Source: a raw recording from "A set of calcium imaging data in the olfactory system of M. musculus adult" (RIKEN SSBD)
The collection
In vivo two-photon GCaMP imaging of the adult mouse olfactory system (sensory neurons, their axon terminals in glomeruli, mitral/tufted cells), made to compare activity during nasal airflow and during odors at several dilutions. Narrow strips are scanned at about 28 Hz to follow single sniff cycles.

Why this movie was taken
It is one trial of a series with benzaldehyde or valeraldehyde under periodic or continuous airflow. Here the labels indicate benzaldehyde 1:100 and periodic airflow, one artificial sniff per 0.6 s. The signal is GCaMP (variant not recorded) in mitral/tufted cells, inferred to be their dendrites in glomeruli. Both panels show the same 509 x 24 µm strip, 0.66 µm per pixel. Top: fluorescence (gray). Bottom: dF/F against the mean of 47-52 s, blurred by 4 µm; black no change, red +30%, yellow +80%, white +150% or more, blue -25%, cyan -50%. The 207 frames, 0.106 s apart, each average 3 scans and cover 47.0-68.8 s of a 76 s recording. Odor onset at about 54 s is inferred, not recorded; its end is unknown. No motion or bleaching correction; detector offset not subtracted.

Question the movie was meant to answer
Does calcium change along the strip during pulsed airflow and around odor delivery, and if so where, when and in which direction?

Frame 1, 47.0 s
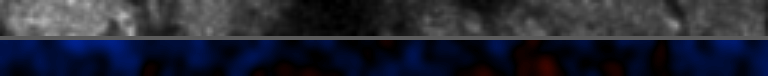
The mitral and tufted cells are near their resting calcium level, with pulsed airflow presumably reaching the nose but odor not yet expected. Their apical dendrites branch inside glomeruli, where sensory axons carrying one receptor type release glutamate onto them, while periglomerular and short-axon cells inhibit the same tufts. From other work, sensory neurons also respond to airflow itself, so each sniff can drive a brief depolarization and calcium entry through voltage-gated channels and NMDA receptors, which GCaMP reports with some lag. The experiment asks how benzaldehyde changes this sniff-driven activity: some glomeruli may be excited, others inhibited, and the coupling to each 0.6 s pulse may shift.

The strip crosses several patches of GCaMP-filled neuropil, probably separate glomerular tufts, brightest at one end; the dark gap between them is probably a space between glomeruli or a blood vessel. Resting brightness also reflects expression and depth, so the brightest tuft need not be the most active. Most of the neuropil sits slightly below the 47–52 s mean, with only small, weak patches above it. That fits a trough between sniff responses, but noise or slight movement could do the same, and one frame cannot show a rhythm.

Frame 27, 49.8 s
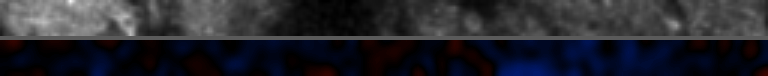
Calcium in the mitral and tufted tufts rises and falls together before the expected odor time, without a net shift. Most of the neuropil peaks near 47.2, 47.7, 48.4, 49.0 and 49.5 s, about one artificial sniff apart, and at 49.8 s it is passing back through its mean on the way down. Swings this regular fit airflow-evoked input, with sensory axons depolarizing the dendrites at each pulse and calcium being cleared between pulses. That supports the earlier trough reading.

The tufts do not swing equally. The tuft beside the brightest one and a small tuft beyond the dark gap swing most, by roughly 15% either way, against about 9% in the brightest tuft. The former has fairly sharp borders that suggest a single glomerulus. These dendrites may receive stronger airflow drive, or more periglomerular inhibition between pulses. The dark gap changes little and landmarks hold position, arguing against large lateral movement, but a small focus shift remains possible. Odor responses must exceed this baseline fluctuation.

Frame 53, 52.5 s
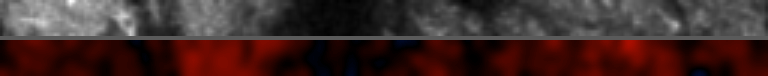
The mitral and tufted tufts keep following airflow input, with no lasting change before the expected odor time. Calcium is high across most of the neuropil at 50.2, 50.8, 51.4, 52.0 and again by 52.5 s, and low at 50.5, 51.1, 51.7 and 52.3 s. The cycle is therefore 0.6 s long, one response per air pulse. In a trial of the same series with continuous airflow this rhythm is nearly absent, which ties it to the pulses and not to breathing or slow drift.

Coupling differs in strength more than in timing. The tuft beside the brightest one swings strongly within a sharp border, as expected if its dendrites share one receptor input. Beyond the dark gap, a small tuft swings about as strongly, from roughly -16 to +14%, and rises no later than its neighbors, so before odor the tufts share one sniff phase. The current high is another sniff peak, not an odor response.

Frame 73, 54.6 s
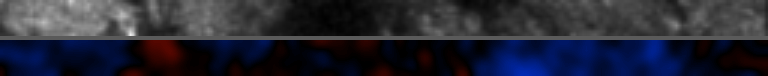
The mitral and tufted tufts keep following the airflow pulses through the inferred odor onset near 54 s, with no sustained odor response yet. Calcium is high at 52.5, 53.2 and 54.3 s and low at 52.8, 53.6 and 54.6 s, as the 0.6 s cycle requires. Each pulse probably drives glutamate release from sensory axons, then calcium is cleared before the next one.

The tuft beside the brightest one swings strongly again, up to about +20% at 52.6 s. At 54.6 s, however, it falls only to about baseline, as do the central and far-end tufts, while the small tuft beyond the dark gap and the broad neuropil before the far end drop clearly, by roughly 8–12%. That may be an early odor effect in some glomeruli or ordinary cycle-to-cycle variation. The small tuft rises and falls with its neighbors, so there is no sign of a separate sniff phase.

Calcium also appears raised, by about 7%, in the dim strip next to the brightest tuft at 54.6 s, but a slight focus change there could produce this, so persistence over later sniffs is the test.

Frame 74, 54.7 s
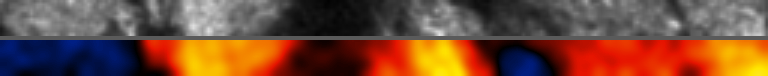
Most of the mitral and tufted tufts now show an abrupt calcium surge, probably the first benzaldehyde-laden sniff. Within one 0.1 s step, the tuft beside the brightest one and the central patch beyond the dark gap rise from near baseline to about 50–70% above it. The far neuropil goes from about 8% below its mean to about 30% above, and its far end reaches about 60%. This far exceeds the earlier airflow swings. Landmarks stay in place, so movement is an unlikely cause.

Such a fast, near-simultaneous rise suggests sensory axons of several receptor types releasing glutamate together, plausible for a 1:100 odor. It starts where a sniff trough is due, about 0.2 s before the next peak, so the odor drives these dendrites from the very start of the pulse and calcium is probably still climbing.

The brightest tuft and a small spot beyond the gap stay slightly below baseline, as an ordinary trough would leave them. They may lack effective receptor input, receive it later or be inhibited, but the dip is no deeper than earlier troughs. The far neuropil's low at 54.6 s now looks more like a sniff trough than odor suppression.

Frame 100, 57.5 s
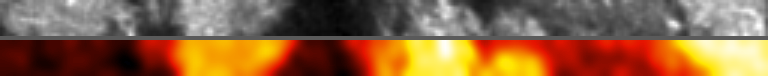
The mitral and tufted tufts have turned benzaldehyde into a sustained but sniff-modulated response, and each tuft keeps its own time course. On the first odor sniff the far-end tuft already reaches about +150% at 54.8 s and the central patch beyond the gap about +127% at 54.9 s. Both then empty and refill every 0.6 s; the central patch returns to +130–140% at each peak and falls to about +35–50% in each trough, so each pulse adds calcium on top of an elevated level.

Other tufts fade. The neuropil between these patches surges to about +145% on the first sniff, peaks at only about +30–35% on every later one, and soon empties to baseline between pulses. The tuft beside the brightest one declines from about +95% to +77%. The brightest tuft responds late, gaining about 22% at 55.2 s, and its peaks shrink to under 10% by 57.0 s. Sensory-neuron adaptation or feedback inhibition of their axon terminals probably contributes, and could differ with receptor affinity.

The small spot called unresponsive or inhibited at 54.7 s was simply late: it climbs over about 0.3 s to roughly +85% by 55.1 s and stays raised through the troughs, suggesting later receptor recruitment, delayed release from inhibition, or slow calcium clearance.

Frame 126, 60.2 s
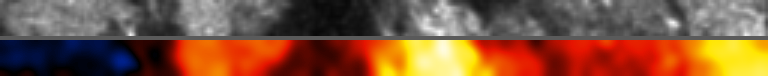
The mitral and tufted tufts hold a near-steady benzaldehyde response, still shaped by each sniff. The central tuft peaks at about +130% on every pulse. At the 58.9 s trough, the central and far-end tufts fall to about +40–50% and the neuropil between them reaches baseline, then all refill by 59.2 s. The far-end tuft's peaks slip from about +146% to +121% and the tuft beside the brightest one from about +77% to +63%, so adaptation is now mild, with glutamate release and calcium clearance nearly balanced.

The small tuft beside the central one is out of step: raised at 58.9 and 59.3 s, lowest at 58.4 and 60.2 s when its neighbor is strong. Over these cycles it peaks about 0.17 s after the central tuft, although before odor it rose no later. The lag therefore came with the odor. It recurs on every sniff and includes rises while neighbors fall, so slow clearance alone is insufficient. Delayed sensory input or local inhibition could explain it; in other work, glutamate transients onto mitral and tufted dendrites also vary in onset latency (PMC8059884).

The brightest tuft dips slightly below baseline at 57.9, 58.4 and 60.2 s, while others are high, because its weak swing also peaks about 0.17 s late. A delayed drive fits this better than steady lateral inhibition.

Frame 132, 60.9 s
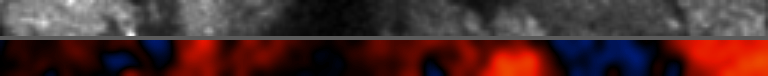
The mitral and tufted tufts lose much of their benzaldehyde response as an expected sniff peak fails to appear on time. Calcium peaks near 60.3 s in the central and far-end tufts, then falls without rebound. By 60.9 s, just over one cycle after the strong 60.2 s state, the central tuft is close to baseline and the far-end one only about 30–35% above it, both lower than at the 58.9 s trough. This suggests sensory axons released little glutamate on this cycle while dendrites kept clearing calcium. Odor may be ending, or one air pulse may be missing or delayed; the next cycles should tell.

The neuropil between these tufts empties fastest, dipping below baseline by 60.7 s, probably from lost drive, perhaps with lingering inhibition. The small tuft beside the central one peaks near 60.5 s, roughly 0.2 s later, again supporting a delayed sniff phase. The brightest tuft rises slightly to about +4% near 60.5 s as others fall, which fits its late rhythm, though relief from lateral inhibition is not excluded.

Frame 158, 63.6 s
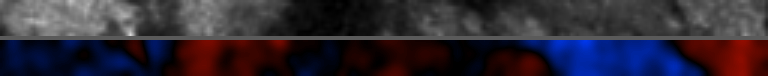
The mitral and tufted tufts leave the benzaldehyde state and regain their airflow-driven cycling within about three pulses. The brightest tuft still rises to about +7% at 61.0 s, so the air pulse probably arrived on time while the strongly driven tufts failed to answer it. The central tuft undershoots to about -12% at 61.3 s, then peaks at only +6% at 61.5 s, +27% at 62.1 s and almost +40% at 62.8 s, and stays at that strength on the 63.3 s pulse. Odor delivery has therefore probably ended, and sensory release or dendritic excitability, depressed just after it, has recovered.

Recovery differs between tufts. The far-end tuft stays roughly 15–20% raised even in troughs, from lingering odor or slow clearance. The neuropil before it runs from about -14% to just below baseline, so it stays low even at sniff peaks. That suggests post-odor suppression, perhaps through periglomerular inhibition or depressed sensory release; uniform bleaching would not spare its neighbors.

The small tuft beside the central one loses its response more slowly, nearing baseline by 62.2 s, and it no longer swings strongly with the pulses as it did before odor. Its slight rise at 63.6 s, as its neighbor falls, hints that a weak delayed phase persists without odor.

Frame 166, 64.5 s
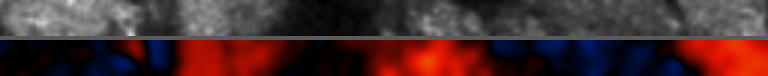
The mitral and tufted tufts still answer each air pulse, with a strength that has now settled. Calcium in the central tuft jumps from near baseline at 63.7 s to about +35% at 63.9 s, is mostly cleared by 64.1–64.2 s, and rises again to about +30% by 64.5 s, one 0.6 s cycle later. The first of these peaks matches those at 62.8 and 63.3 s. This fast rise and slower fall fit a synchronous burst of sensory glutamate followed by calcium clearance and slow GCaMP decay. The swing exceeds the roughly 10% rises seen before odor, perhaps from residual benzaldehyde or a lasting change in synaptic gain.

The neuropil before the far-end tuft drops to about -14% between pulses but nears baseline at 63.9 and 64.5 s, so its drive persists. The brightest tuft rises slightly with the others at 63.9–64.0 s, so the clear lag it had during odor has mostly gone.

The small tuft beside the central one is near baseline at 63.9 s and highest around 64.0–64.1 s, supporting a weak delayed phase without strong odor drive.

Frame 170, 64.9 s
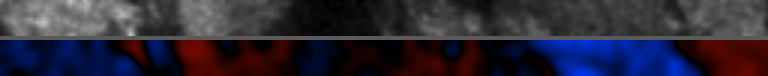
The mitral and tufted tufts complete another air-pulse response, with calcium peaking at 64.6 s and mostly cleared 0.3 s later. The central tuft reaches about +38%, close to its 63.9 s peak, then falls steeply to near baseline by 64.8–64.9 s. This repeat suggests that each pulse still releases a similar burst of sensory glutamate, and favors regular drive over a single large cycle. Dendritic pumps and buffers probably then lower calcium.

The far-end tuft peaks and fades about one frame before the tuft beside the brightest one, which holds more of its rise at 64.7 s, perhaps through earlier input or faster clearance at the far end. The far-end tuft now drops to roughly +10%, so its lingering elevation is shrinking.

The neuropil before it sinks again to about -14%, only slightly below its pre-odor troughs, while its peak stays below baseline instead of rising about 10% above. Its pulse response is therefore reduced more than its resting level. The brightest tuft rises slightly at 64.6 s and dips by 64.9 s, which again favors weak in-phase drive. The small tuft beside the central one changes too little to time its phase.

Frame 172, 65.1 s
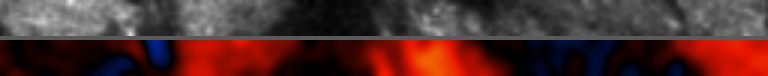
The mitral and tufted tufts start their next air-pulse response on schedule, about 0.6 s after the 64.5 s rise, so regular airflow drive continues. The central tuft climbs from near baseline to roughly +18% and then +38% within 0.2 s, as expected if a burst of sensory glutamate opens calcium entry faster than the dendrites clear it. That is already the height of recent peaks.

The tufts rise in a slightly different order. The far-end tuft makes most of its gain by 65.0 s, while the tuft beside the brightest one rises more evenly over both steps. The brightest tuft also gains mainly in the second step, going from just below baseline to slightly above it. Since the far-end tuft also faded first in the last cycle, earlier input now seems likelier than faster clearance alone.

The neuropil before the far-end tuft recovers from about -14% to its baseline. Its pulse response is present but its peak falls short of the roughly +10% it reached before odor, so a mild loss of sensory drive, perhaps with lingering inhibition, fits.

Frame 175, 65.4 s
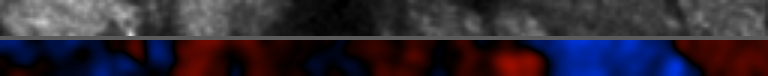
The mitral and tufted tufts complete this air-pulse response and return toward rest, except for one small tuft that fills as the others empty. The central tuft peaks near 65.1 s and falls to about baseline by 65.4 s, mostly after 65.2 s, as expected when a short glutamate burst ends and dendrites clear calcium. The neuropil before the far-end tuft sinks again to about -14%, and the brightest tuft dips slightly below baseline.

The small tuft beside the central one climbs from baseline at 65.1 s to about +15% by 65.4 s, roughly half a cycle late. This is the clearest evidence so far for its delayed phase without strong odor drive. Late-activated sensory axons could cause it, since glutamate onset is known to vary between mitral and tufted tufts (PMC8059884), or early periglomerular inhibition could hold its dendrites back.

The far-end tuft and the tuft beside the brightest one hold until 65.2 s and then empty together, so the far end does not lead this decay.

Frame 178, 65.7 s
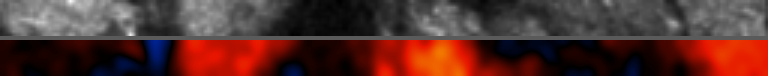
The mitral and tufted tufts start another air-pulse response about 0.6 s after the 65.0 s rise, so the regular drive persists. They stay in their trough through 65.5 s. The central tuft then reaches about +31% by 65.6 s and +43% by 65.7 s, slightly above recent peaks and consistent with a fresh burst of sensory glutamate.

The onset order seen at 65.0 s repeats. The far-end tuft and the neuropil before it make most of their gain by 65.6 s, the latter from about -10% to baseline. The tuft beside the brightest one splits its gain between both steps, and the brightest tuft edges above baseline only in the second. Earlier input to the far end is therefore plausible, though the lag is only about half a frame to one frame.

The small tuft beside the central one does the opposite, falling from about +15% to +7% as its neighbors fill. This strengthens its delayed phase, but passive calcium clearance and early periglomerular inhibition would both explain the fall.

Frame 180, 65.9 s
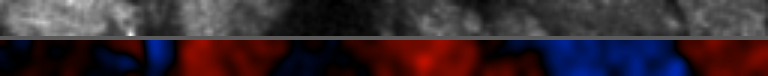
The mitral and tufted tufts pass this air pulse's peak, near 65.7 s, and lose calcium together, as expected when the burst of sensory glutamate ends and dendritic pumps and buffers take over. The central tuft falls slowly at first, from about +43% to +35%, then steeply to +16%. It is not yet empty, so the trough probably comes about one frame later.

Emptying is uneven. The far-end tuft drops from about +34% to +10%, a larger fraction than the tuft beside the brightest one, which keeps about half its rise. That fits earlier input to the far end, but faster clearance remains possible. The neuropil before it sinks from baseline to about -9%, mostly after 65.8 s, on its way to its usual trough.

The small tuft beside the central one stays about 5–10% raised as its neighbors fall. This suits its delayed phase, but it has not clearly risen. The dim strip next to the brightest tuft stays about 10% low throughout, so it is not following the pulse; slight focus drift or steady inhibition could explain that.

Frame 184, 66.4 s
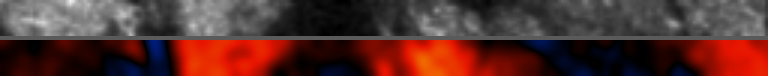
The mitral and tufted tufts empty to their trough and then answer the next air pulse on schedule, about 0.6 s after the last rise, so regular drive continues. The central tuft reaches baseline at 66.0 s and climbs through about +13% and +29% to +39% by 66.4 s. The rise is fairly even over these three steps, as expected while sensory glutamate release keeps calcium entry ahead of clearance.

The far-end tuft reaches about +24% by 66.3 s and nearly levels off, while the central tuft and the one beside the brightest, at about +34%, are still gaining. All three start together at 66.2 s, however, so earlier saturation or briefer input fits as well as the earlier input I favored. The neuropil before the far end recovers from about -12% to baseline, and the brightest tuft again follows weakly in phase.

The small tuft beside the central one is raised about 10–12% at 66.0–66.2 s, during its neighbor's trough, and dips slightly at 66.3 s, modestly supporting its delayed phase.

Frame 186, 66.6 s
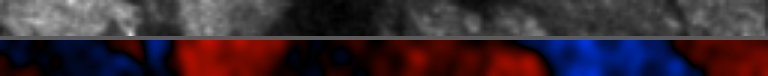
The mitral and tufted tufts pass this pulse's peak and lose calcium, except the small tuft beside the central one, which gains it. As sensory glutamate release wanes, the central tuft drops from its 66.4 s peak near +39% to about +24%, then +10%. The tuft beside the brightest one falls more gently, from about +34% to +18%; the brightest tuft slips just below baseline.

The far-end tuft also loses most of its calcium in the second step, so it does not lead this decay. That weakens the earlier-input idea for this cycle: the decay order varies, perhaps with clearance or local inhibition. The neuropil before it falls from baseline to about -12%, its usual trough.

The small tuft climbs from roughly +11% to +17%, with a sharp border against the falling neuropil. Slow clearance cannot produce a rise, so late sensory input or release from early periglomerular inhibition is more likely, as at 65.4 s.

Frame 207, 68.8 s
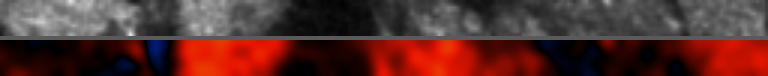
The mitral and tufted tufts end the movie still driven by airflow, with no return of the sustained benzaldehyde response. Calcium peaks at 66.9, 67.5, 68.2 and 68.7–68.8 s and is low between, at 67.3, 67.9 and 68.4–68.5 s, so every 0.6 s pulse is answered. Central peaks stay at about +32–41%.

Recovery is now closer to complete in some tufts. The far-end tuft empties to within about 5% of baseline between pulses, so its lingering elevation has nearly gone. The neuropil before it still falls to about -13% but now peaks slightly above baseline, hinting that its suppression is easing. The tuft beside the brightest one does the reverse: it has crept upward over the last few seconds and stays about 15–20% raised even in troughs, perhaps from a slow return of tonic drive, though focus drift is possible.

The small tuft beside the central one has crept up too, and is strongest, about +26%, at 68.4 s as others empty, and weaker at 68.8 s as they fill. This supports its delayed phase, from late input or early inhibition, although its swing is now much smaller than before odor.

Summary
Mitral and tufted dendrites receive glutamate from sensory axons in glomeruli, while local interneurons inhibit them; GCaMP reports the resulting calcium. Before odor (47–54.6 s), the tufts rose and fell together by about 10–15% either way, once per 0.6 s air pulse. At 54.7 s calcium surged within one 0.1 s step in most tufts, probably on the first benzaldehyde-laden sniff. The far-end tuft reached about +150% and the central tuft +127% by 54.9 s. The neuropil between them surged to about +145% on that first sniff only, then peaked near +30%. The response settled into a sustained, sniff-modulated state until about 60.3 s: central peaks held near +130%, far-end ones slipped to about +120%, the tuft beside the brightest one declined from about +95 to +60%, and the brightest tuft gained little. Calcium collapsed by 60.9 s, probably because odor ended. Central pulse responses were almost lost at first, then regrew over about three pulses and stayed near +32–43% from 62.8 s to the end. The far-end tuft's residual elevation shrank, while the tuft beside the brightest one crept upward.

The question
Yes, calcium changes with time and place. A 0.6 s rhythm runs before, during and after odor. A continuous-airflow trial of the same series shows almost none of it before or after odor, so air pulses cause it. Around odor the dominant direction is up, from 54.7 s to about 60.5 s, strongest in the central and far-end tufts. Decreases are weaker: the central tuft undershoots to about -12% at 61.3 s, and the neuropil before the far end falls to about -14% between later pulses. A repeat benzaldehyde trial shows the same pattern. Odor timing is inferred and no blank was examined, so benzaldehyde as the cause and true inhibition remain unproven. Lateral movement was small, but focus drift could affect small changes, and with detector offset left in, true fractional changes are probably larger.

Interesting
1. The small tuft beside the central one changes its sniff timing with odor. Before odor it swings strongly and in phase; during benzaldehyde it peaks about 0.17 s after the central tuft; afterward its swing shrinks from about 14% to 3% and it fills as neighbors empty (65.4, 66.6 and 68.4 s). The repeat trial agrees, while in a valeraldehyde trial it keeps nearly the same phase as its neighbors. I am confident of the lag, not of its cause. Late sensory input fits, since glutamate onset varies between tufts (PMC8059884), as does early periglomerular inhibition. Imaging sensory axons and blocking GABA receptors locally would separate these.

2. The neuropil before the far-end tuft answers only the first odor sniff fully, and after odor its pulse peaks fall from about +10% to roughly baseline while its troughs deepen only slightly. Reduced sensory release, lingering inhibition or both could explain this. Confidence is high for the first-sniff drop and moderate for the later loss. Glutamate imaging on the same dendrites, with and without GABA blockade, would test it.

3. Central air-pulse responses are nearly twice as large after odor as before, in this trial and the repeat. Residual benzaldehyde carried by each pulse or a lasting gain in sensory transmission could explain this. Confidence is high for the size, low for the cause. Measuring odor with a photoionization detector and comparing blank trials would help.

